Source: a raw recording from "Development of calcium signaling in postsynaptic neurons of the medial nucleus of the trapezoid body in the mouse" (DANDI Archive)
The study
The MNTB is an auditory brainstem relay of glycinergic neurons, each driven by a giant glutamatergic synapse, the calyx of Held. The authors imaged calcium in slices from mice aged one day to three weeks, spanning hearing onset (about day 12), during receptor agonists or electrical stimulus trains, to ask how receptor-mediated calcium signalling changes with age.

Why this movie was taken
It is one of many recordings across ages and agonists, not chosen for its content, and may be uneventful. NMDA, agonist of NMDA-type glutamate receptors, was applied to an MNTB slice from a female mouse, postnatal day 14; application times and dose are not stored. Widefield GCaMP fluorescence brightens as calcium rises. Left: fluorescence, fixed contrast, not bleach-corrected. Right: smoothed change from each pixel's first-40-s level, roughly bleach-corrected using the last 40 s (black -7.5%, dark grey none, white +22.4%); slow changes may be distorted. Motion is uncorrected: paired light and dark edges suggest movement, slowly darkening cells may be bleaching, and bands or uniform shifts may be optical. 100 frames, about 6 s apart, 0 to 595.1 s; every second raw frame, pixels binned 4x4. Scale not recorded; view may be rotated or mirrored.

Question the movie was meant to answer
Does fluorescence in the MNTB change during the NMDA recording at this age, and if so where, when and in which direction?

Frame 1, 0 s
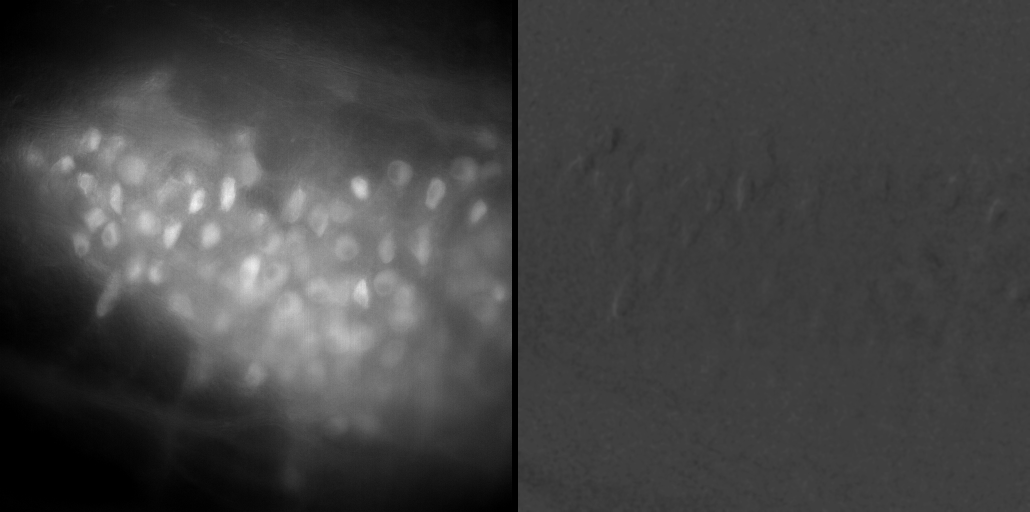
The medial nucleus of the trapezoid body appears here as a dense cluster of GCaMP-expressing somata, bounded by dim, faintly fibrous tissue that probably includes trapezoid body axons. Each principal neuron normally receives one calyx of Held, whose glutamate opens AMPA and NMDA receptors; the neuron then fires with precise timing and sends glycinergic inhibition to other auditory nuclei. NMDA receptors admit calcium, but magnesium blocks them near rest, so bath-applied NMDA must act on whatever unblocked current remains, and any depolarization could recruit voltage-gated calcium channels. From other work, NMDA receptor expression at this synapse falls during development, yet receptors persist after hearing onset and shift toward GluN2A/2C (PMC5541344); GluN2C-containing receptors are blocked less by magnesium (PMC3405031). A P14 response could therefore be reduced without being absent, and the recording tests how much calcium entry remains.

The neurons are at baseline now, with no cell-wide calcium rise: the change map is nearly flat, and paired edges on several somata indicate slight tissue displacement. Resting brightness differs between cells, which could reflect GCaMP expression, focal depth or resting calcium. Some somata form rings around a dimmer centre, consistent with indicator excluded from the nucleus, while others are filled and bright, possibly because of nuclear indicator or poorer health after slicing. The haze between them comes probably from deeper somata and neuropil.

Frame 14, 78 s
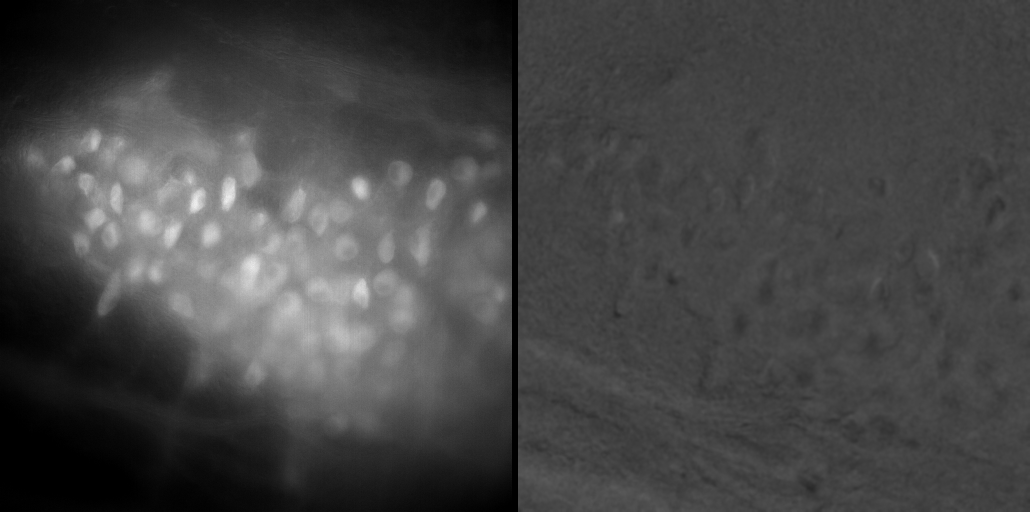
Most MNTB neurons still show no calcium rise by 78 s, so either NMDA has not reached them or too little current escapes magnesium block to lift calcium detectably. One small soma near the nucleus's narrow end is the exception: it lightens as a unit from about 60-66 s, by only 1-2%, without a paired dark edge. A single neuron rising alone is more likely spontaneous than the start of a drug response, though a very early responder is possible. Several out-of-focus somata on the deeper-looking, hazier side instead become slightly darker than baseline, gradually from about 54 s and by 1-2% at most. Local bleaching or a small focus change could do this; a fall in resting calcium is possible, but nothing here separates it from them.

The tissue is also creeping by a tiny fraction of a soma width: thin bright crescents persist along the edges of a few somata, and fine streaks emerge in the fibrous tissue beside the nucleus, probably trapezoid body axons. Because those fibres and the somata change together, slight slice movement or focal drift explains this better than synaptic signalling. Cell swelling could also shift edges, but no soma clearly enlarges.

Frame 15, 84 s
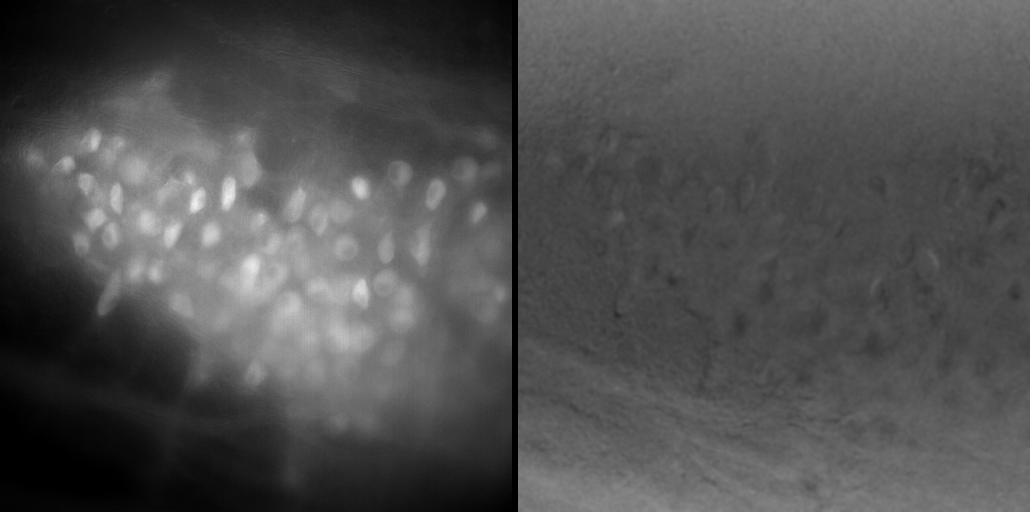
Calcium is rising in one MNTB neuron at 84 s, the small soma near the nucleus's narrow end that had begun to lighten earlier: it is now about 2% above baseline across its whole body. No other soma brightens as a unit, the deeper somata that had darkened remain slightly darker than their surroundings, and the edge crescents are unchanged. A lone active cell could be firing spontaneously or be an early responder; for the rest, this leaves open whether NMDA has arrived or whether magnesium block keeps calcium entry below detection.

Signal also rises, within one 6-s step, in the dim tissue on both sides of the nucleus, by about 4% and fading smoothly toward the cell cluster. Calcium in axons, glia or neuropil should follow fibres or cell outlines, but this gradient crosses fibres and the nucleus border without respecting either, and the middle of the nucleus scarcely shares it. It is therefore most likely stray light or an illumination change. A diffuse neuropil signal is less likely, but one frame cannot exclude it.

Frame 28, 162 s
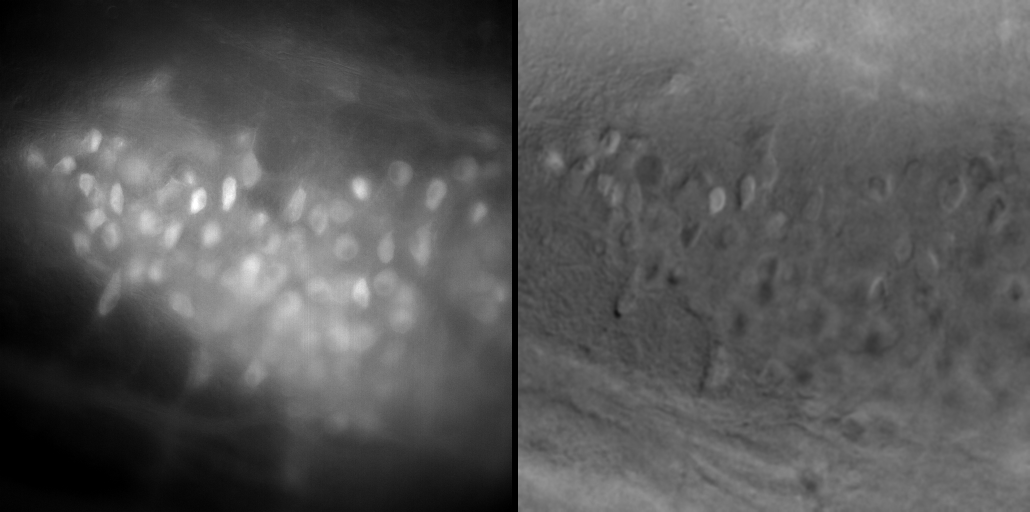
A second MNTB neuron now raises its calcium as a whole cell, and at 162 s a wider rise may be starting. A soma in the sharply focused part of the nucleus brightens from about 126-132 s and keeps rising to 162 s, by about 7%. It fills as a unit with little paired dark edge, so movement alone explains it poorly. At 162 s a soma at the narrow end reaches about 6%, and a few others lighten by 2-4%. NMDA receptor current, perhaps with voltage-gated calcium entry, is a plausible cause of the newest rises, but the isolated earlier cells could be spontaneously active: the small soma that was rising at 84 s peaked near 5% at 102-108 s and faded to about 2% by 120 s. Most neurons stay flat, and the deeper ones stay dark.

Blurred patches appear in the fibrous tissue on one side of the nucleus at 162 s, brightening by 4-5% in one step while the tissue on the opposite side does not change. That one-sided, patchy pattern argues against the earlier optical swings. Out-of-focus axons, glia or neuropil could produce it, and it arrives just as the first group of somata begins to lighten.

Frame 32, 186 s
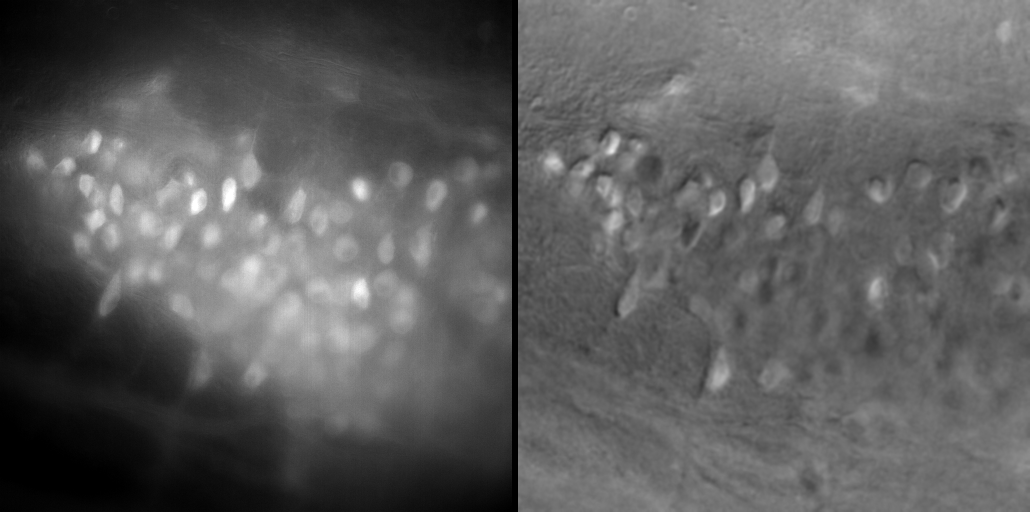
Neurons across the MNTB now raise their calcium almost together, the strongest evidence so far for an NMDA response. Within two frames, 168-174 s, somata at the narrow end, in the sharply focused group and along both borders brighten as whole cells by roughly 5-14%, including the pear-shaped border cell and its smaller neighbour; the spindle-shaped border cell and the small soma that was active earlier follow by 186 s. About half of the somata that can be followed take this step. Such near-synchrony suggests that a bath-applied agonist reaches many cells at once, opening NMDA receptors and, as depolarization relieves magnesium block, perhaps voltage-gated calcium channels. Five other agonist recordings from this study, at three ages and including AMPA, also turn upward at about 150-175 s, which favours timed application over chance activity. Spreading network activity could contribute.

The first responder holds its rise near 8-9%. The slice also begins to slide, non-uniformly and still by well under a tenth of a soma width in most places, so movement sharpens edges but does not create these filled cells. The patches in the fibrous tissue peak around 168-174 s and then begin to ease. Many blurred, deeper somata rise by only a few percent or stay dark, perhaps through later drug access, weaker receptors or overlying haze.

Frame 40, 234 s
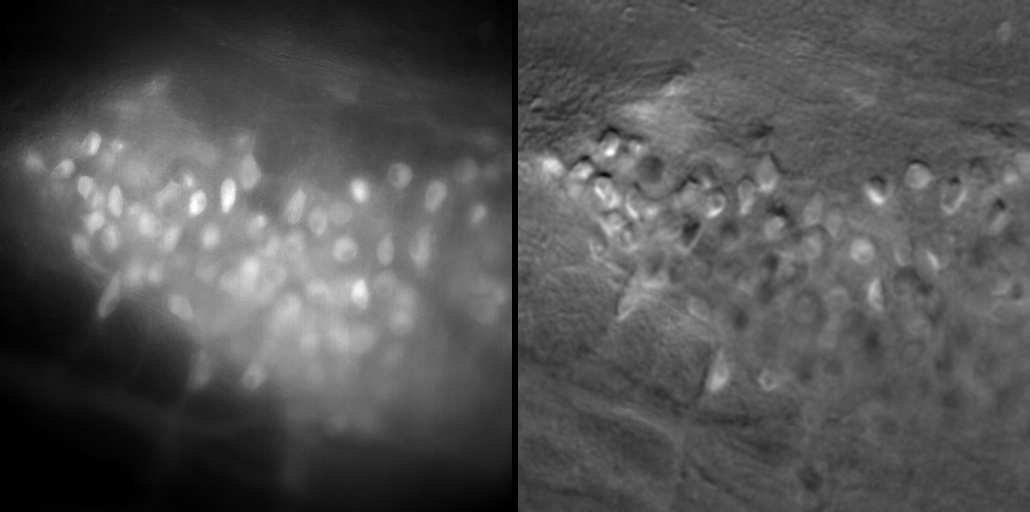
Calcium is accumulating in more MNTB neurons while the first group largely keeps its signal. One ring-shaped soma inside the nucleus starts to rise around 186-192 s and is about 14% above baseline by 234 s, visible in raw fluorescence too, while a border soma fills in to about 10%. Several blurred cells in the middle of the nucleus climb more slowly. Earlier responders lose only a little: an elongated soma in the sharp group slips from about 11% to 8-9%, and the spindle-shaped cell stays near 8-9%. Sustained elevation fits continuing NMDA receptor current, perhaps with voltage-gated entry, only partly offset by extrusion, buffering or desensitization. The late starters could lie where NMDA arrives later, could have weaker receptors, or could be recruited by firing neighbours. The deepest-looking neurons remain nearly flat.

The slice now slides steadily, most at the narrow end, where somata shift by roughly an eighth of their width and show paired light and dark edges; brightening along those edges is displacement, although whole-cell rises survive when the shift is followed. A hazy patch grows beside the narrow end, perhaps neuropil, glia or defocused cells, while the patches in the fibrous tissue lose nearly half of their rise. Tissue on both sides of the nucleus then dims abruptly between 228 and 234 s without the middle of the nucleus taking part, another probable optical dip.

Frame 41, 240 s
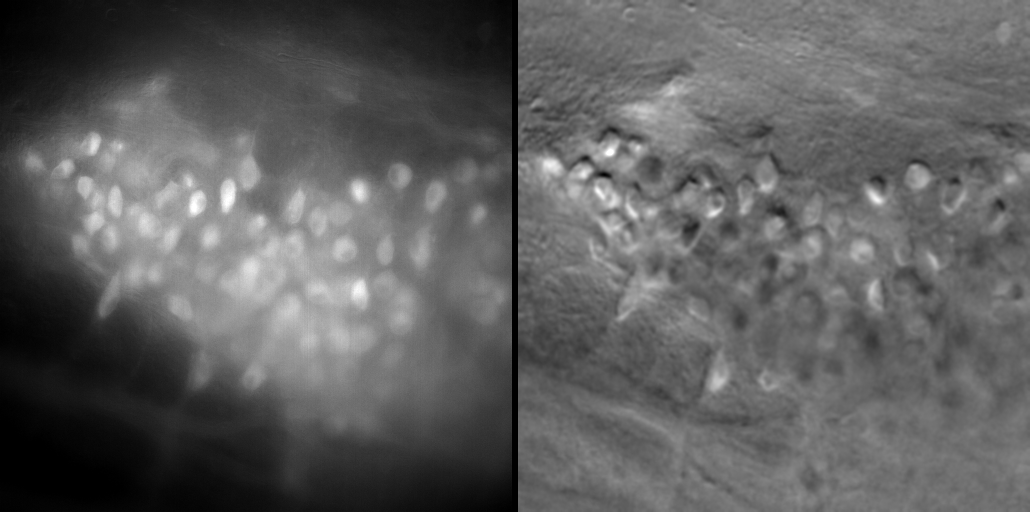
The MNTB neurons largely hold their raised calcium over this 6-s step, and the late responders gain a little more. The filled soma on the nucleus border climbs by about 3% and a blurred neighbour of the ring-shaped soma by about 2%, while the ring-shaped soma itself gains only about 1%, so its rise may be levelling off. The interior cells probably reflect real calcium entry, because the middle of the nucleus is almost untouched by the simultaneous change in background; the border soma's gain may include a small share of it. Early responders stay roughly level. Many of the deepest-looking somata are still close to their starting level, so the response is widespread but uneven.

The larger change is a smooth brightening of the dim tissue on both sides of the nucleus, weakest toward the cell cluster. It ignores fibres and cell borders and comes right after the opposite shift, so fluctuating stray light or illumination explains it better than calcium in axons, glia or neuropil. The dimming at 234 s was therefore a brief dip, not a lasting reversal of the 84 s step.

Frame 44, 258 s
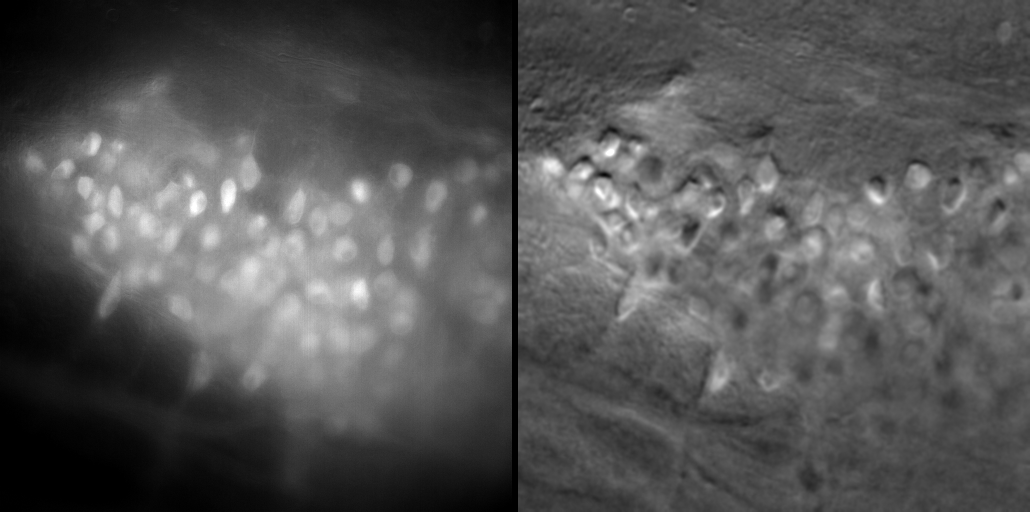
Calcium keeps building in the middle of the MNTB, with new cells adding to those already raised. The ring-shaped soma inside the nucleus reaches a plateau near 16% at 246-252 s and eases only slightly, to about 15%, by 258 s. A neighbour just beside it, faint before, climbs from about 5% at 240 s to 10% at 258 s as a rounded whole cell. Two blurred profiles on the deeper side, one soma-like and one elongated, also brighten gradually, the soma-like one to about 11%, hinting that NMDA is now engaging some deeper cells. The filled border soma peaks near 14% at 246 s and is just starting to decline. In most cells entry and removal therefore seem close to balance at a high level, rather than passing the signal from one neuron to another. Different delays could reflect uneven NMDA access, receptor number or magnesium block, and spontaneous activity could still contribute to single cells.

The tissue on both sides of the nucleus dims abruptly between 252 and 258 s, again without respecting cell borders and without a matching change in the middle of the nucleus, which fits another optical shift. That shift cannot explain interior neurons brightening as their surroundings darken.

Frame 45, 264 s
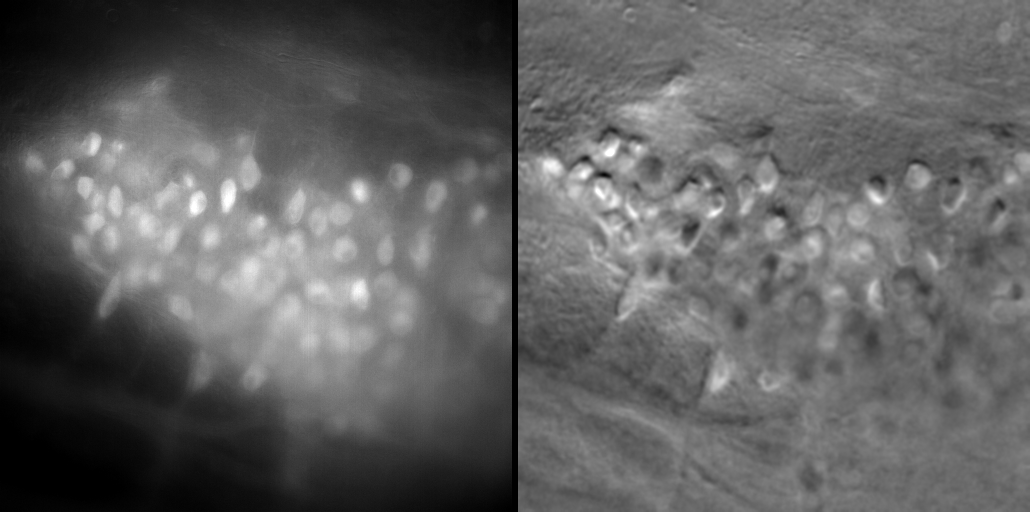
Calcium is still rising in the rounded soma that had been lightening at 258 s: by 264 s it gains about another 3%, reaching 13%, and its whole body stands out more clearly from the neuropil, without the paired dark edge expected from movement. One previously weak soma in the sharp part of the nucleus gains about 1%. Both fit delayed NMDA-driven entry through receptors and perhaps voltage-gated channels, but spontaneous activity remains possible. Other raised somata largely hold their signal, and the deepest-looking cells remain close to or below their starting level, so the response is broad but patchy.

The tissue on both sides of the nucleus brightens again, undoing the 258 s dimming. The smaller, blurred neighbour of the pear-shaped border cell lightens with it, but that cell joined the earlier common rise and lies where this background shift is strong, so its change is not evidence of a late recruit. The rapid reversal across fibres and cell borders strengthens the optical explanation. The two deeper profiles gain little, so they offer no new evidence that NMDA is spreading deeper.

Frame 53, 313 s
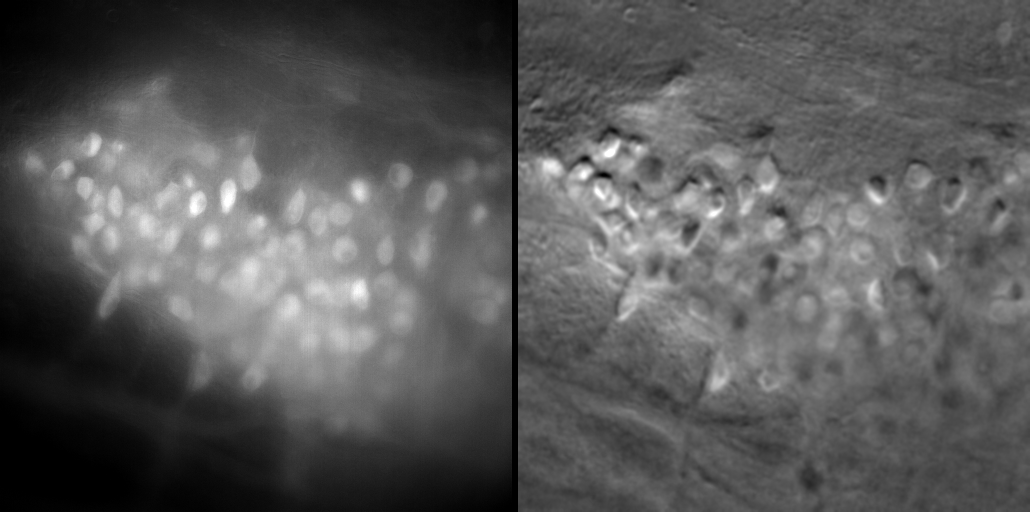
The MNTB calcium response reaches its broad maximum in this interval: fluorescence across the middle of the nucleus, in somata and the haze between them, climbs to about 8% above its starting level around 288-300 s, then eases to about 7% by 313 s. A nucleus-wide rise this slow fits sustained NMDA-driven entry spreading through many cells and their processes, with defocused somata and neuropil supplying the haze. Because the middle of the nucleus hardly shares the background swings, stray light does not explain it.

Neurons on the deeper, hazier side join last. A blurred, ring-like soma there starts to lighten around 283-289 s and fills to about 10% by 307-313 s, also in raw fluorescence. Farther into the deeper group, another soma lightens gradually from about 295 s, by only 2-3%, while a dark patch beside it fades; bleaching alone would not reverse, so a calcium rise or focus shift must contribute there. Delayed NMDA penetration into the slice could explain this order, but weaker receptors or spontaneous activity are not excluded.

The filled border soma falls from about 12% to 8%, probably as extrusion and buffering outpace entry or receptors desensitize, while the ring-shaped soma slips only from 15% to 12%. The surrounding tissue dims between 307 and 313 s, resembling earlier optical shifts; the deeper somata brightened before this and stay raised through it.

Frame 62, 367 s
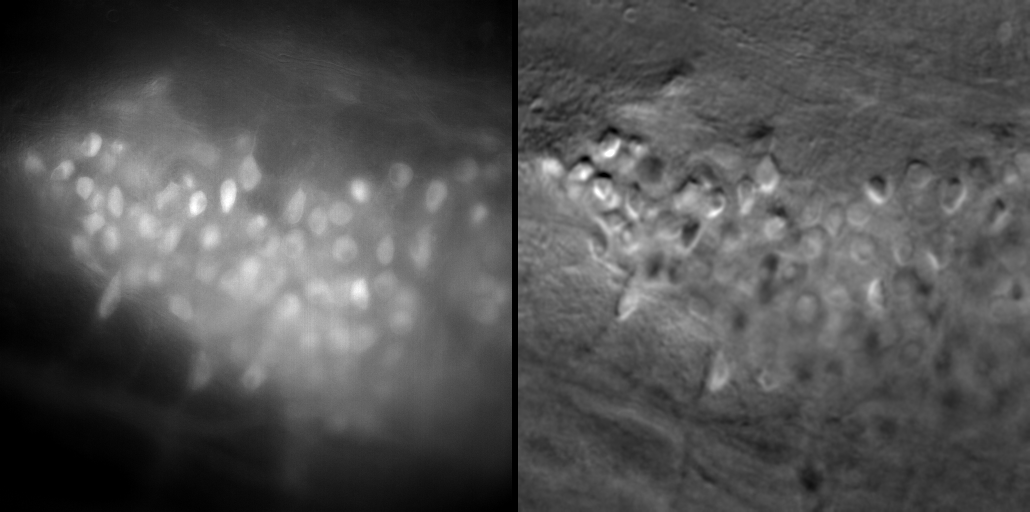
The MNTB calcium response is now receding gradually across the nucleus: a typical soma falls from about 7% to 4-5% above its starting level, and the haze between cells falls with it. The filled border soma loses more than half of its remaining rise, the blurred ring-like soma on the deeper side drops from about 10% to 6%, and the soma farther in sinks back to baseline while the dark patch beside it returns. The ring-shaped soma inside the nucleus declines from 12% to 8-9% and still stands above the neuropil. That return in the deepest cells suits a transient calcium rise over slow bleaching, although a focus shift could also be reversible.

Extrusion and buffering probably now outpace entry, through NMDA washout, receptor desensitization or fading network firing; without application times these cannot be separated. Recovery is not uniform: the spindle-shaped border cell hardly changes near 11%, and the pear-shaped border cell loses only a little.

The surrounding tissue lightens by 325 s and darkens again at 355 s, another probable optical swing. The somatic fading began before that darkening and also occurs in the middle of the nucleus, so it is not its result.

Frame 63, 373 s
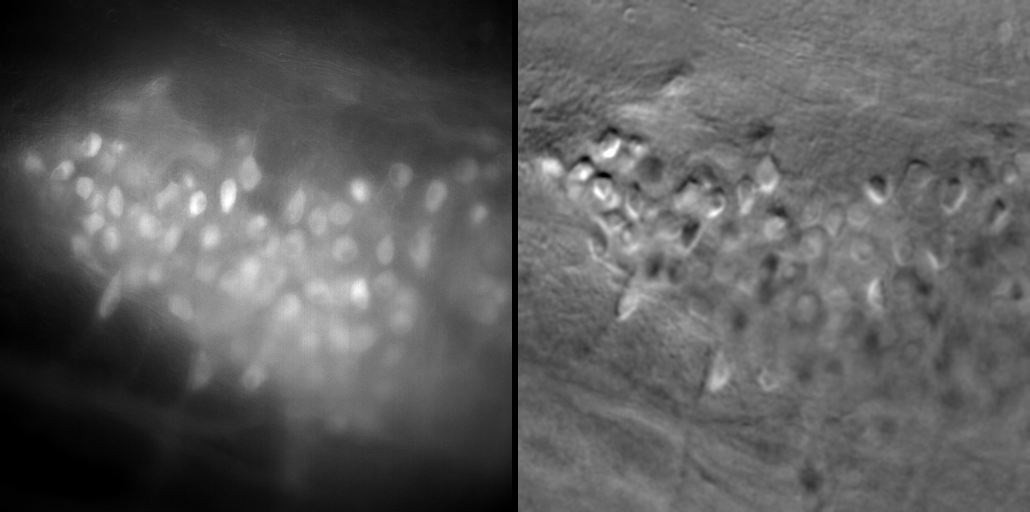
The MNTB neurons barely change their calcium over this 6-s step, and much of the response is still present. The ring-shaped soma inside the nucleus remains about 8% above its starting level, a typical soma about 4%, and the pear-shaped border cell keeps its signal; no new whole-cell rise appears. Deeper neurons that had fallen below baseline look slightly less dark, but the tissue around them lightens by a similar amount, so this is not evidence of renewed calcium entry. Crescents and paired edges also persist on the same somata, which suggests the slice has moved little since 367 s.

What changes is the dim tissue on both sides of the nucleus and, at its margin, the deeper tissue, which brightens smoothly across fibres and cell borders and undoes the preceding darkening. This is probably another optical swing, because the middle of the nucleus does not share it. The steady somatic pattern through it fits a response roughly half recovered, but one interval cannot distinguish NMDA washout from desensitization or quieter firing.

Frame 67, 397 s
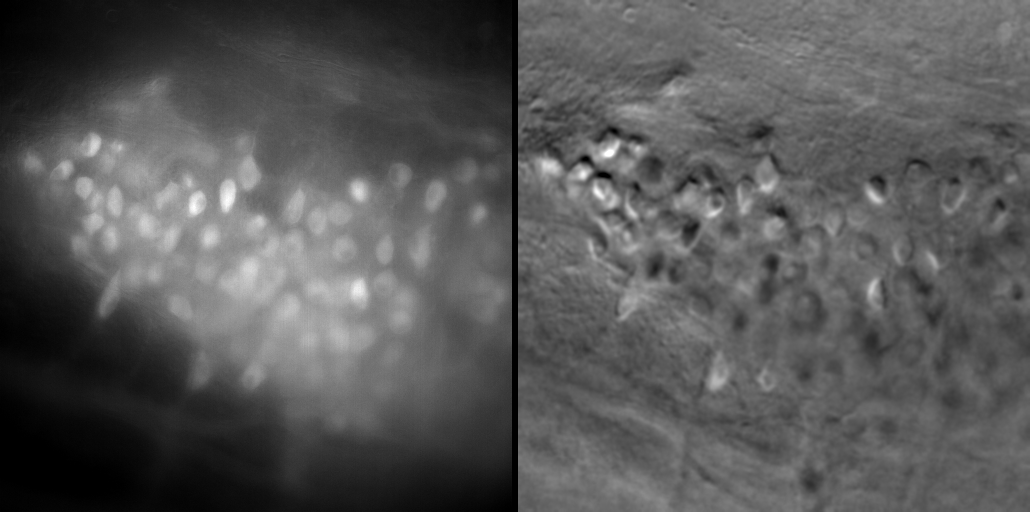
The MNTB neurons now lose their remaining calcium signal quickly: across the nucleus the typical rise falls from about 4% to under 2% within 24 s, faster than at any earlier time. The blurred ring-like soma on the deeper side drops from about 6% to its starting level, until its rim is darker than the neuropil and its centre barely stands out. The ring-shaped soma inside the nucleus falls from 8% to 3%, and the spindle-shaped border cell starts to dim too. Calcium extrusion and buffering probably exceed the remaining entry, most simply because NMDA is washing out, although receptor desensitization or quieter firing would look the same. The pear-shaped border cell and some somata at the narrow end hold more of their rise, so recovery still differs between neurons.

The tissue between the somata falls in step, including in the middle of the nucleus where the background swings are weakest. Defocused neurons and neuropil losing calcium explain that better than an optical swing, though slow bleaching adds to it. An elongated soma in the deeper half becomes slightly lighter along one side, but that edge pattern fits movement better than calcium entry.

